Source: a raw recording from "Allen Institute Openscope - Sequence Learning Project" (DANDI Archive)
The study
Head-fixed mice on a running wheel passively watch three 2 s greyscale natural movie clips (A, B, C) while a multi-plane two-photon microscope images four visual cortical areas at two depths each. Random-order sessions come before and after training with the fixed sequence A-B-C. The study asks whether cortical neurons come to predict a learned sequence, and whether this is common to several areas.

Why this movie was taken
It is one excerpt of many, not chosen for what it shows. Awake female mouse 703102 (142 days, Cux2-CreERT2;Camk2a-tTA;Ai93), 41 min into a training session, repeats 406-416 of 500, after 3 earlier training sessions. One plane of posteromedial visual cortex (PM), 259 µm deep. GCaMP6f in upper-layer excitatory neurons brightens when a cell fires. Left: fluorescence. Right: same field as dF/F, 0% (black) to +46% (white), against each pixel's median in this clip, so decreases and steady activity do not show; flickering speckle is noise. 142 frames over 59.32 s (about 0.42 s each, 4 raw frames averaged), smoothed; 1.21 µm per pixel. C is on screen at 0 s; A starts at 0.8 s, B at 2.8 s, C at 4.8 s, repeating every 6 s without gaps. Running speed 0 cm/s throughout.

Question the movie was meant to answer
Which cells in this PM field change in fluorescence, when, and is there any relation to the clips or their order?

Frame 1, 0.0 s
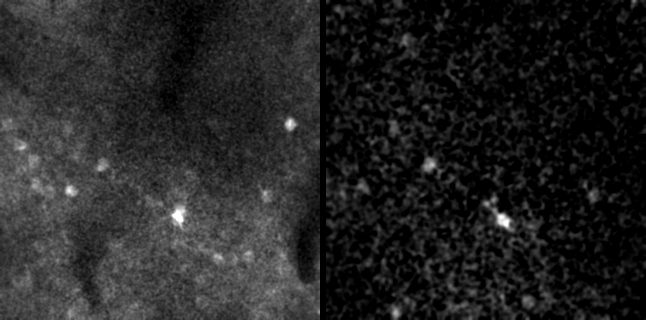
The system is a patch of upper-layer cortex in PM, a higher visual area that receives much of its drive from primary visual cortex. Its excitatory neurons combine this feedforward input with local recurrent and long-range feedback signals. When a cell fires, calcium enters through voltage-gated channels and GCaMP6f brightens, then fades over some hundreds of milliseconds or more, so fluorescence lags and smooths the spikes. The mouse has seen A-B-C many times. If these circuits learned the order, some cells might fire at a fixed phase of the 6 s cycle or before their clip, though a cell simply tuned to one clip would also repeat every cycle.

At this moment, with C on screen and the mouse still, activity is sparse. One central neuron is strongly above its own median, with a thin extension that could be a dendrite, a neighbour or slight tissue movement. A second cell toward the left is moderately raised, and a few others faintly. Two other bright somata show little dF/F, so their brightness is probably near their usual level, from high expression or sustained calcium. The dark bands are probably blood vessels or their shadows. Without a preceding frame, the central cell's onset is unknown, so its activity cannot yet be tied to C.

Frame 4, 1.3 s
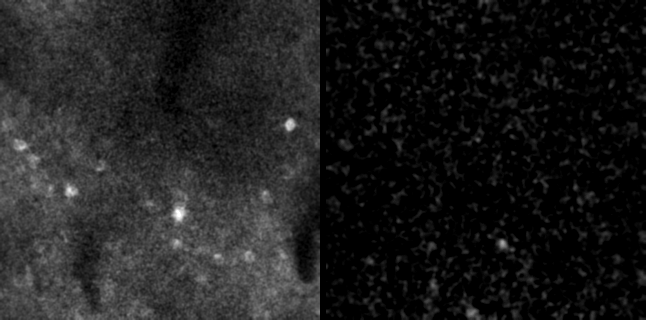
The small active set turns over as C gives way to A. The central neuron's excess falls sharply by 0.4 s and is nearly gone by 0.8 s, while the cell to its left stays raised at 0.4 s and then drops. Both are probably clearing calcium after firing that ended before A could act. The central soma still looks bright with little dF/F, so much of its brightness is its usual level. Its earlier rise was lopsided and its thin extension vanished within one frame, but the tissue stayed in place sideways, so calcium in one flank and a process, or in a close neighbour, is likelier than movement.

A neuron just below it becomes visible by 0.4 s, still during C, and stays moderately raised at 1.3 s, about 0.5 s into A. Because the rise precedes A, A's images cannot have started it. A soma at the lower edge also fires at 0.4 s and fades at once. Late-C drive, anticipation or spontaneous firing all remain possible, and only recurrence at this phase would narrow them. No broad response accompanies A's onset.

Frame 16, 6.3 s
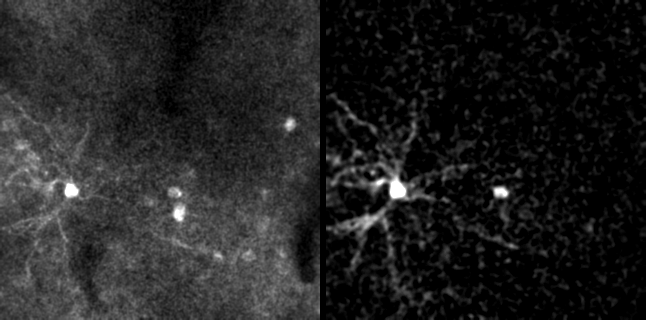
The neuron on the left has just fired strongly, probably a burst. Its soma shows no clear excess at 5.9 s, but by 6.3 s, about 1.5 s into C, soma and radiating dendrites are bright. Spikes that travel back into dendrites open voltage-gated calcium channels, which probably explains the filled arbor, though local dendritic spikes could add. A smaller soma just above the central neuron brightens in the same window. Shared C drive, recurrent input or coincidence could explain the pairing.

Another small soma above the left neuron saturates first, at 5.0 s, only about 0.2 s after C starts, and a cell below and right of it rises moderately with it. Fast drive by C's first images fits, as does anticipation, because a 0.4 s frame cannot resolve so short a delay. A soma above the central neuron had risen at 4.2 to 4.6 s, late in B.

The neuron below the central one faded by 2.1 s and has not clearly returned at 6.3 s, which weakens reliable phase locking. The central neuron's processes rose faintly at 4.6 s, just before C, and faded by 5.5 s. B's onset brought no broad response.

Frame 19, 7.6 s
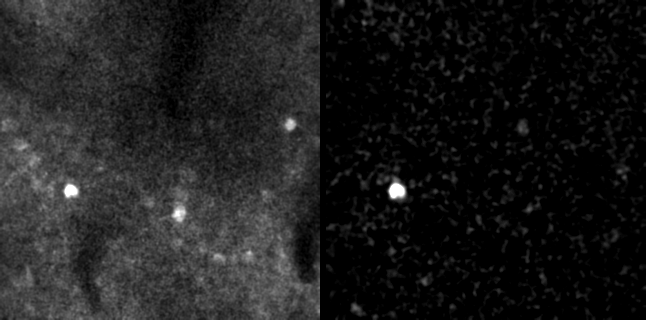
The left neuron is probably clearing the calcium from its burst, and its dendrites recover before its soma. The arbor is weaker by 6.7 s, mostly reduced to one process by 7.2 s, and gone by 7.6 s. Thin dendrites have more membrane per volume, so pumps empty them faster than the soma. The soma still looks saturated, so it could be decaying unseen, or further spikes could be sustaining it. Because its rise preceded A, which began at 6.8 s, its brightness now is not evidence of a response to A.

The soma above the central neuron loses its excess by 6.7 s, as a different neuron to its right brightens for a single frame. GCaMP6f's fast decay makes a few spikes plausible for both. The newcomer also rose too early for A to have driven it. No broad response follows A. The left neuron was quiet at 0 to 0.4 s, at the same late phase of C; the cell raised then lies above and right of it. This burst is therefore its first, and says nothing yet about phase preference.

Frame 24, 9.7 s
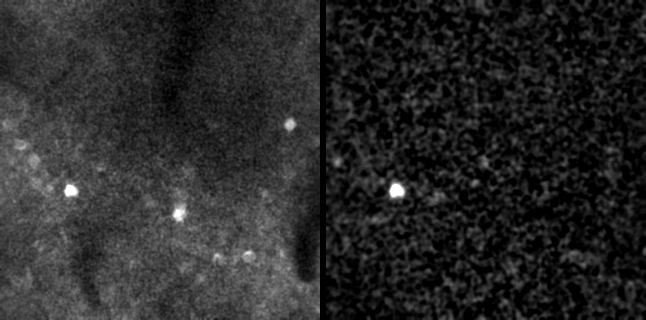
The left neuron is probably clearing calcium through A, then firing again after B begins. Its somatic excess shrinks from 7.6 s to a minimum at 8.8 s, around B's onset, then recovers to a compact, strong signal by 9.3 s and a larger one by 9.7 s. The decline supports the earlier idea of unseen decay in a saturated soma, though it is small. Its slowness is unusual for a few spikes with GCaMP6f, so occasional firing during A is likely. No arbor reappears, suggesting weaker renewed activity than the burst during C. B could have driven the recovery, but recurrent or spontaneous firing could too.

A faint rise spreads across the field at 9.3 and 9.7 s. It is about as large over the blood vessels, which contain no indicator, and it appeared at the same phase of the previous B, so light from the screen is likelier than neuropil calcium. It accounts for only part of the soma's recovery. A soma below and left of the central neuron rises faintly at 8.8 s, exactly as A gives way to B, and did so barely at 2.5 s. A cell beside the lower-left vessel fires at 8.0 s, 1.2 s into A.

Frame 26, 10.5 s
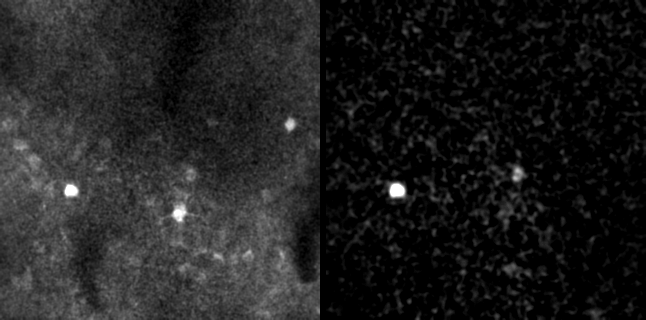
The left neuron keeps firing through the middle of B, probably in repeated spikes. Its soma stays saturated in dF/F from 9.7 to 10.5 s, with no arbor. GCaMP6f would normally fade noticeably in that time after a few spikes. The field-wide rise has gone by 10.5 s while the soma holds, which strengthens the case that its recovery was real firing rather than a baseline shift. C starts only at 10.8 s, so C's images cannot be sustaining it. At the same phase of B one cycle earlier, this cell showed no comparable signal, so neither B tuning nor anticipation of C is reliable so far; a persistent active state is as plausible.

A soma above and slightly right of the central neuron brightens moderately at 10.5 s, possibly from a few spikes late in B. The central neuron's fine processes also become clearer, with little dF/F, and other somata change sharpness, so a slight focal shift could contribute to both.

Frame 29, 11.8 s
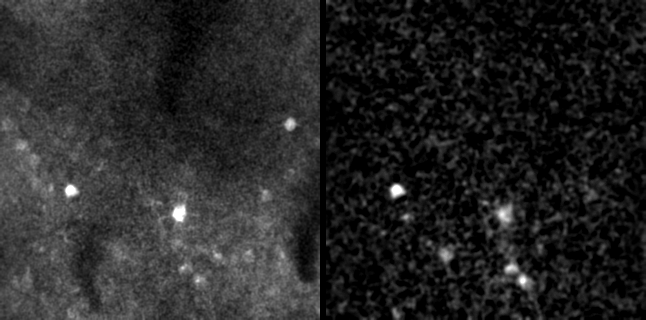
The central neuron fires strongly around the switch from B to C, probably in a short burst. By 10.9 s its soma and dendrites brighten together, too large and branched a change for the focal shift I suspected at 10.5 s. The dendrites mostly clear by 11.4 s while the soma stays raised, as in the left neuron's burst. C began at 10.8 s, leaving little time for visual delay and indicator rise, so late-B drive, anticipation of C or spontaneous firing are likelier than a response to C's images. Its processes also rose faintly at 4.6 s, the same transition one cycle earlier, which makes it a candidate for phase locking, though two unequal events cannot separate B tuning from prediction.

By 11.8 s, 1 s into C, several small somata below it brighten. C or local recurrent input could recruit them, but a focal shift could contribute. The left neuron stays bright without a new arbor, so its earlier burst during C has not yet recurred.

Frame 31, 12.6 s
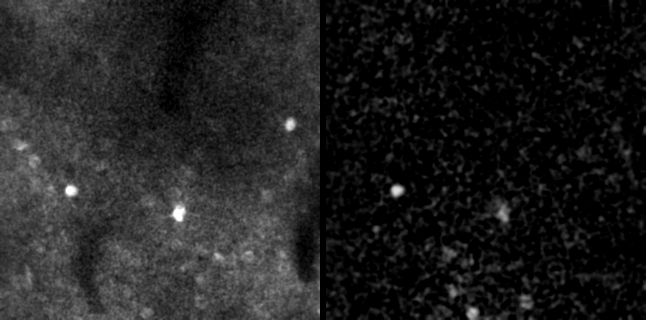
The active set turns over again late in C, without a synchronous response. The two small somata below the central neuron lose their excess together, weaker by 12.2 s and nearly gone by 12.6 s. That smooth fade fits GCaMP6f clearing after a few spikes in each, and makes a focal shift less likely as the whole explanation for their rise. Shared input could have paired them, but once is not enough to say. Meanwhile a soma near the lower edge appears at 12.2 s and strengthens by 12.6 s, with weaker signals nearby. Because A begins only at 12.8 s, A's images did not start it.

The central neuron keeps clearing its burst, leaving a weak, uneven excess. The left neuron's soma finally dims slightly, with no arbor, though it has now passed the phase of its strong burst one cycle earlier. C therefore does not reliably trigger that burst, which favours intermittent or state-dependent firing, although weaker C drive could be hidden by its already high calcium.

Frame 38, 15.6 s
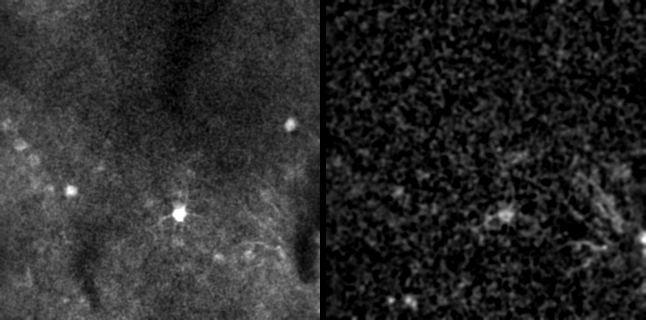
Two neurons now fire together about 0.8 s into B, after the population had fallen nearly quiet. Between 15.1 and 15.6 s the central soma and its dendrites brighten, and a fan of processes lights up beside the vessel near the right edge, converging toward a bright spot that is probably a bursting neuron's soma. A small focal shift would not easily explain this converging fan. The timing leaves room for a visual response to B, though shared recurrent input or coincidence remains possible. The central neuron's earlier burst came around the B-to-C switch, so firing this early in B weakens its locking to that transition and its case for anticipating C.

Through A, the left neuron's soma fades to a faint excess by 15.1 s without an arbor, so its long active state is ending. The soma below and left of the central neuron fires clearly at 14.7 s, at the A-to-B switch, where it rose faintly in both earlier cycles, making it a phase-locking candidate. Late-A drive, anticipation of B, or chance would fit. The cell beside the lower-left vessel fires 1.1 s into A, as it did one cycle earlier, which fits A drive. There is still no common response to A.

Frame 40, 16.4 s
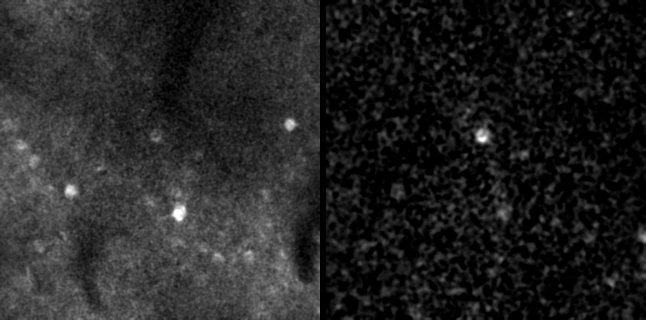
The two neurons that fired early in B are now clearing their calcium, while a different cell takes over late in B. The fan of processes beside the vessel loses its excess by 16.0 s, but the bright spot at the edge persists, dimmer, to 16.4 s. Fast dendritic clearing with a slower soma matches the earlier bursts and supports reading the spot as that neuron's soma. The central neuron follows the same course, its dendrites fading before its soma.

By 16.4 s, a soma above and left of the central neuron brightens sharply from at most a faint excess at 16.0 s, probably with a few spikes or a short burst. Its dim centre fits GCaMP6f being largely excluded from the nucleus. Because C starts only at 16.8 s, its images cannot have caused this. The same soma rose at 4.2 to 4.6 s and weakly at 10.1 s, also in the second half of B, so it has favoured late B in three successive cycles. Late-B drive is the simplest reading, and anticipation of C cannot be excluded.

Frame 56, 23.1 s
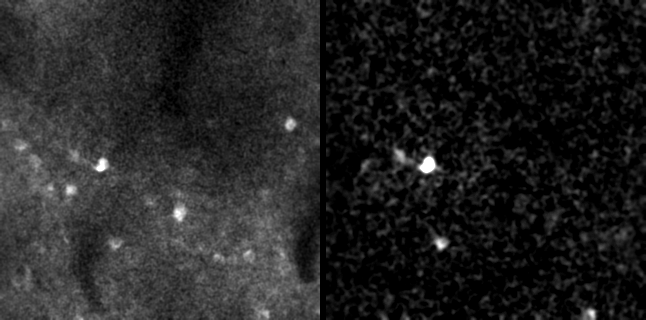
PM recruits several separate neurons around two successive B-to-C switches. At 16.8 to 17.2 s the edge neuron beside the vessel fires again, the central neuron rises modestly, and the left-of-centre cell brightens with a small soma beside it. At 23.1 s, 0.3 s into C, the left-of-centre cell is strongly bright, probably bursting, after rising at 22.7 s, and the same small neighbour joins. That neighbour also fired alone of the two at 5.0 s, so it is a separate neuron rather than a dendrite. The cell below them fires as well, as it did moderately at 5.0 s. The neighbour has now brightened within about 0.3 s of C's start in three of four cycles. Fast C drive or anticipation would fit; the left-of-centre cell's start before C favours late-B input or anticipation.

Between these switches, the central neuron fades slowly through A, suggesting extra spikes. A soma above and left of it rises from 19.8 s, saturates by 20.6 s and is gone by 21.9 s. That firing began about 1 s into A, before B. The A-to-B candidate is faintly raised at 20.6 s, keeping its phase. The central and edge neurons show no excess 1.1 s into B, which weakens B as a reliable cause of their earlier co-firing.

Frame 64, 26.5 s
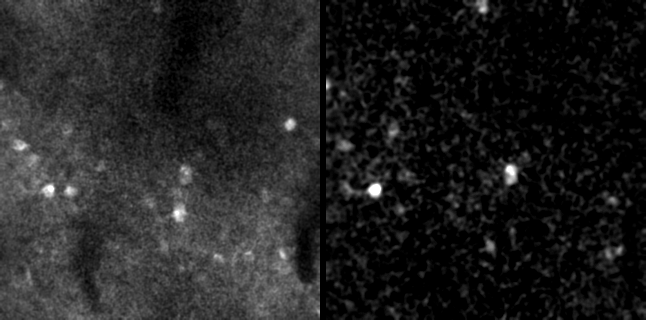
The active set passes from a cell left of centre to cells that fire during A. The left-of-centre neuron falls from saturated to faint by 24.0 s, then rises strongly again at 24.4 s, late in C, and fades through A. The second rise probably reflects new spikes. A lower-edge soma fires with it at 24.4 s, as it did late in C at 0.4 and 12.6 s. The other somata of the 23.1 s group lost their excess within one frame while the tissue stayed in place, so each probably fired only a few spikes.

A neuron near the lower-left corner peaks at 25.2 s, 0.4 s into A. A neuron farther left shows no clear excess at 25.2 s but is saturated by 25.7 s, 0.9 s into A, and stays so at 26.5 s, probably a burst or repeated spiking. These onsets leave room for visual drive by A, but no comparable firing was seen in earlier A's. By 26.5 s, a soma above the central neuron fires too, and the A-to-B candidate below and left of it begins to rise, 0.3 s before B. Late-A drive, anticipation of B or recurrent input fit.

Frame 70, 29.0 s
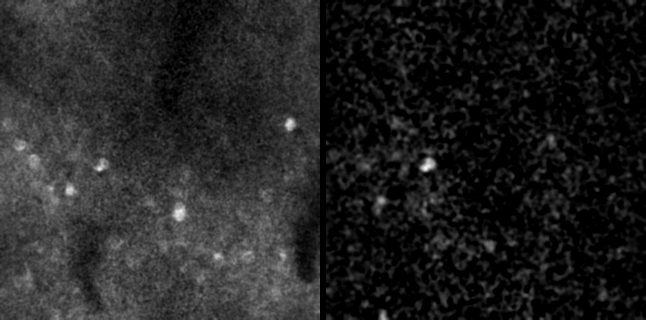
PM's most regular neuron fires again at the A-to-B switch, and one cell left of centre fires again at the B-to-C switch. The soma below and left of the central neuron, already rising at 26.5 s, peaks at 26.9 s and decays as after a few spikes. Its rise came too soon for B's images to start it. It fired clearly at 14.7 s, weakly at 20.6 s and faintly at the two earlier switches, so it has now been raised at five in a row. Late-A drive is the simplest reading, with anticipation of B the alternative.

The far-left neuron and the soma above the central one lose most or all of their excess by 27.3 s, so both stop firing soon after B begins. Near the right-hand vessel, one cell fires briefly, then its neighbour peaks at 27.8 s. B could drive that peak, although the neighbour was already weakly raised before B.

After a quieter moment at 28.6 s, the cell left of centre brightens by 29.0 s, only 0.2 s into C. It was also active at 16.8 to 17.2 s and 22.7 to 23.1 s, so it has fired near this transition in three consecutive cycles. Late-B drive, anticipation or very fast C drive would fit.

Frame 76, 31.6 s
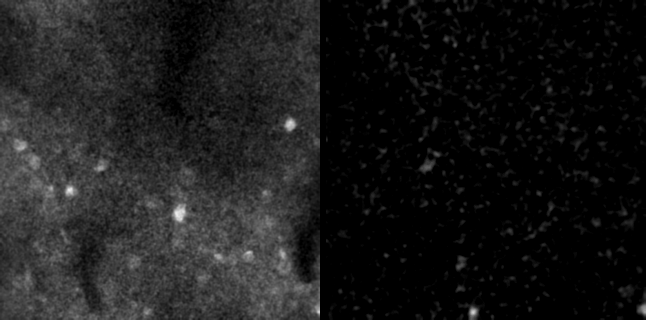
The cell left of centre gives two bouts of firing around C rather than one, and the second fits C drive better. Its small rise at the B-to-C switch weakens by 29.4 s; then the soma saturates at 29.9 s, 1.1 s into C, probably a burst, though no clear arbor lights up. It remains strong to 30.7 s, then fades as A begins, so firing probably stopped late in C. The previous cycle had a similar pair, one near the switch and one late in C, with the reverse balance of strength. My emphasis on the switch was therefore too narrow: this cell could be driven by both late-B and C images, or fire intermittently, and neither requires prediction.

Other cells join only briefly. One beside the right-hand vessel peaks at 30.3 s and loses its excess within a frame, as after a few spikes. By 31.6 s the field is nearly quiet, except for cells at the lower edge; one brightens 0.8 s into A, late enough for A to drive it.

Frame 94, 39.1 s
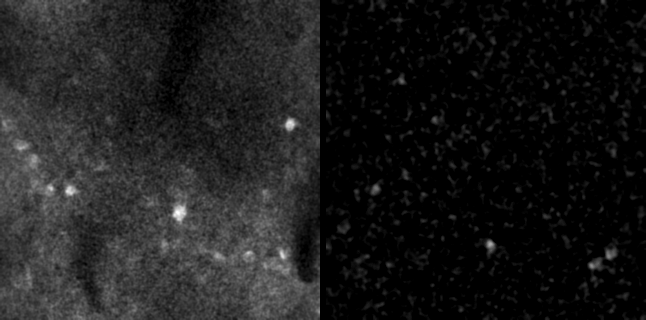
PM keeps its clearest recurring phase, in the neuron below and left of the central one. It saturates at 32.8 s, as A gives way to B, loses most of its excess by 34.1 s, and fires strongly again at 38.7 s, just before B starts at 38.8 s. It has been raised at every A-to-B switch so far, at first faintly. Two somata toward the upper left, one just above the left neuron and one farther up, rose with it at 26.9, 32.8 and 38.7 s, so late-A input, or learned anticipation, reaches several cells. Weaker rises at 29.4 and 35.3 s, early in C, show its locking is not exclusive.

The left-of-centre neuron fires 1.3 s into B, saturates at 34.9 s, just after C starts, and fires strongly again at 35.8 s. The cell below it joins both C bouts, peaking at 36.2 s. Recurrent or shared C drive could explain the pair. A soma below and right of the central neuron fires at 33.7 s, 0.9 s into B, as the field brightens over vessels too, probably from screen light.

A right-hand neuron also saturates at 32.0 s, 1.2 s into A, with a short process. From 36.6 to 37.9 s PM is nearly silent, so A evokes no common response.

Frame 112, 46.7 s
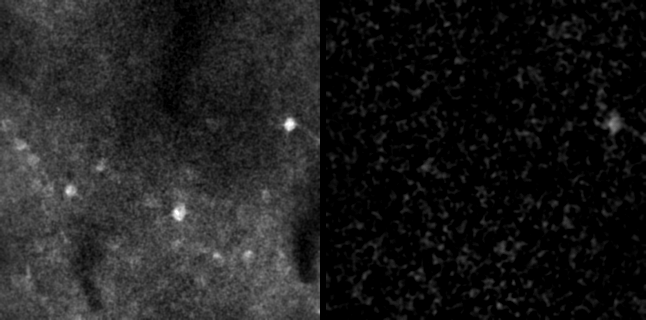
The left-of-centre neuron again fires around late B and C, while a neuron with steady fluorescence finally shows activity. The left-of-centre cell saturates at 40.0 s, 1.2 s into B, is strong again at 40.8 s as C starts, weakens by 41.7 s, and saturates at 42.5 s, late in C. It fires once more at 45.9 s, 1.1 s into the next B, and only a trace remains at 46.7 s. It has now fired at about 1.2 s into B in three successive cycles, and been near baseline from late A to early B, so its activity follows the cycle, broadly. The cell below it fires late in C too, at 42.1 s, as in the previous cycle.

The A-to-B candidate is raised at 44.6 and 45.0 s, spanning B's onset at 44.8 s, so its run continues. Two neighbours, directly below the central cell and farther below and left, fire strongly beside it at 44.6 s, and could be confused with it.

By 46.7 s, just before C, the bright upper-right soma and a process beside it rise together, probably from spikes invading a dendrite. Other steady somata hold their brightness, which makes a focal shift less likely. Late-B drive, anticipation of C or spontaneous firing all fit.

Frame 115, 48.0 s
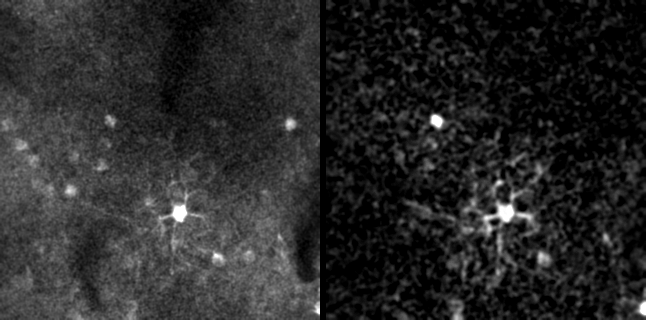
The central neuron fires its most extensive burst so far, and several separate cells join it midway through C. Its soma shows no clear excess at 47.5 s, but by 48.0 s, 1.2 s into C, soma and branching dendrites are bright, probably from back-propagating spikes. A soma above and left of it also saturates, and one below and right rises moderately. That leaves ample time for C's images to act. The central cell was also raised at this phase at 0 s, but its bursts near the B-to-C switch and early in B argue against exclusive C tuning.

The spot at the lower right edge is already raised at 47.5 s and saturates with the central cell. It is a different neuron from the edge cell that burst with the central one at 15.6 s, which lay higher, beside the vessel. The central cell therefore has different partners in B and C, which gives no support to a fixed recurrent pair.

The small soma beside the left-of-centre cell rises at 47.1 s, 0.3 s into C, as it did at 5.0, 16.8 to 17.2 and 23.1 s; this recurrence fits fast C drive or anticipation. A cell below and left of the A-to-B candidate fires at 47.5 s and fades, as after a few spikes.

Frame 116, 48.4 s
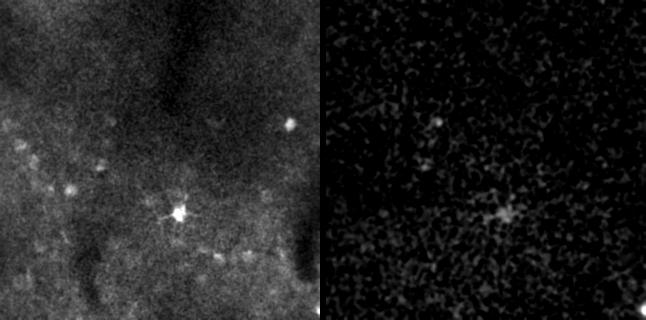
The co-active group breaks up late in C, and only the neuron at the lower right edge stays strongly active. The central cell's soma falls from saturated to a weak, ragged excess by 48.4 s, 1.6 s into C, and nearly all its branches lose theirs. The soma above and left of it is reduced to a faint remnant, while the one below and right shows no clear excess. GCaMP6f can fade this fast after a few spikes, so firing probably stopped around 48.0 s.

The central soma outlasted its dendrites in earlier bursts, and here most of the signal drops almost together, though the soma keeps a remnant. Neurons with steady fluorescence hold their brightness across these frames and the field does not move, so a focal shift is unlikely to have created the arbor; a brief burst followed by fast clearing is the better reading. The edge neuron, still saturated, is probably firing on or clearing a larger calcium load. Shared input may have started the pair together, but it did not keep them equally active, and C alone does not explain that difference.

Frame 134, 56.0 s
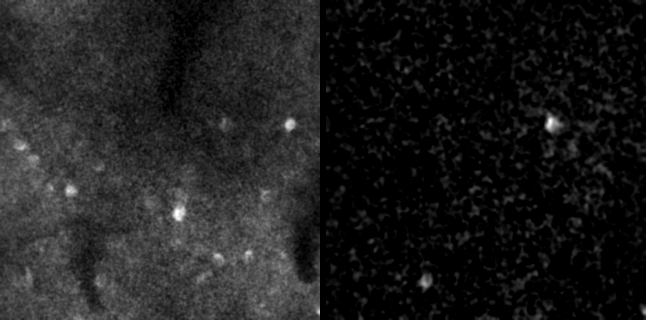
PM keeps recruiting a few neurons at a time, and several now repeat their phase. The cell below and left of the central neuron fires strongly at 50.9 s, 0.1 s into B, and loses its excess by 51.3 to 52.2 s. It has now been clearly active at seven consecutive A-to-B switches, from 14.7 s on. Late-A drive still explains that as well as anticipation of B does.

The lower-right edge neuron stays active into A, fades by 50.9 s, then saturates again at 53.9 s, 1.1 s into C. The soma below and right of the central neuron fires with it, as at 48.0 s, so this pair has co-fired at the same phase of two successive C's. C drive is the simplest reading. The central neuron does not join, so it does not share that input reliably. Earlier in this C, at 53.0 s, the cell below the left-of-centre neuron saturates 0.2 s after C starts.

A cell beside the lower-left vessel rises at 49.6 to 50.1 s and 55.5 to 56.0 s, around 1 s into successive A's. It did the same at 8.0, 13.9, 37.9 and 43.8 s, which makes A drive likely. Other cells fire once, including a strong upper-right one at 56.0 s.

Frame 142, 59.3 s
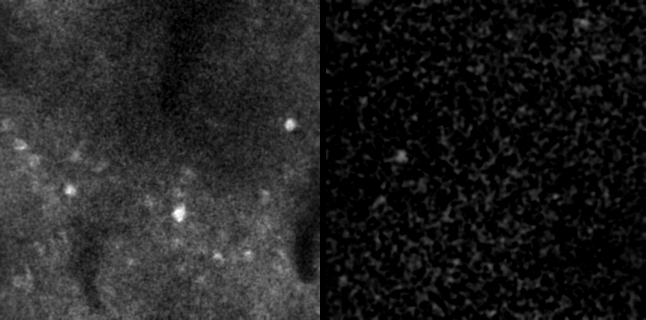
PM ends the excerpt with a few neurons firing at a time, and its most regular cell keeps its phase. A neuron farther below and left of the central one fires strongly at 56.4 to 56.8 s and clears by 57.6 s, as after a short burst. The A-to-B cell, closer to the centre, rises separately at 56.8 s, as B starts, and is nearly gone by 57.2 s. That is its eighth clear event at eight consecutive switches, after faint rises at the first two. A frame averages about 0.4 s, so one event cannot show whether it leads or follows B, but at 26.5 and 38.7 s it rose before B's images could act. Late-A drive explains this as well as anticipation, because the order never changes here; random-order sessions are needed to separate them.

A lower-left soma fires briefly 0.8 s into B, and a soma above the central one rises weakly at 58.1 s, both late enough for B drive. The small soma beside the left-of-centre cell rises by 58.9 s and persists to 59.3 s. It has now brightened at the start of five of ten C's, so fast C drive or anticipation is likelier than chance. Neither B nor C recruits a common response.

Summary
PM's upper-layer excitatory neurons combine visual and recurrent input. Their spikes admit calcium, which brightens GCaMP6f with a lag. Throughout, firing was sparse and passed between small sets of cells; no clip evoked a common response, and a field-wide rise during each B, present over vessels too, is probably screen light.

Beneath this turnover, many cells kept to a phase of the 6 s cycle. One below and left of the central neuron fired clearly at all eight A-to-B switches from 14.7 s on, and faintly at the first two; two upper-left somata often joined it. A small soma beside the left-of-centre cell brightened at the start of five of ten C's. A cell beside the lower-left vessel fired around 1 s into six of ten A's. The left-of-centre neuron favoured late B and C. Others were irregular: the left neuron burst once (6.3 s) and stayed active to about 15 s, and the central neuron burst at 10.9, 15.6 and 48.0 s, at different phases. Dendrites usually cleared before somata.

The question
The movie shows which cells changed and when, and that timing is related to the clips, but not whether order matters. Of 84 active spots, 29 repeated their phase better than shuffled cycles at p < 0.05, where about four are expected by chance; folding at periods 0.3 s or more away gave at most eight. Some spots may belong to one neuron. The A-to-B cell rose before or as B began, so B's images did not start it; late-A drive and anticipation both fit. In a fixed order every clip-tuned cell repeats, so simple tuning suffices. Elsewhere, 97% of AM-PM neurons were movie-tuned, and visual cortical selectivity survived scrambling the frames (PMC10619982). In random-order viewing by this mouse, in area AM, 18 of 87 spots followed clip identity, so fixed order is not required there.

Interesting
First, the left neuron stayed active from 6.3 s to about 15 s, across clip changes, while the mouse was still. This could be a persistent, state-dependent firing mode, or slow calcium clearance in one highly expressing cell. I am fairly sure of the duration, unsure of the cause. Simultaneous electrical recording, with pupil tracking, could separate these.

Second, the A-to-B cell kept its phase but not its strength: barely visible at first, strongest at 26.9 and 32.8 s. Arousal or attention could scale a fixed late-A input, or expectation could drift. I am confident of the phase, unsure of the cause. In mouse V1, ramping before a sequence began was present before training (PMC10849505), so a rise before B need not be learned. Presenting A without B, before and after training, would test it.

Third, the small soma beside the left-of-centre cell and a cell below that pair both fire within about 0.4 s of C's start, sometimes together (5.0 and 23.1 s) and often alone. They may share C-onset input, or its anticipation, that each converts to spikes unreliably. I am fairly sure of the timing. Faster imaging of C after each other clip would show whether they follow C itself or its place in the order.

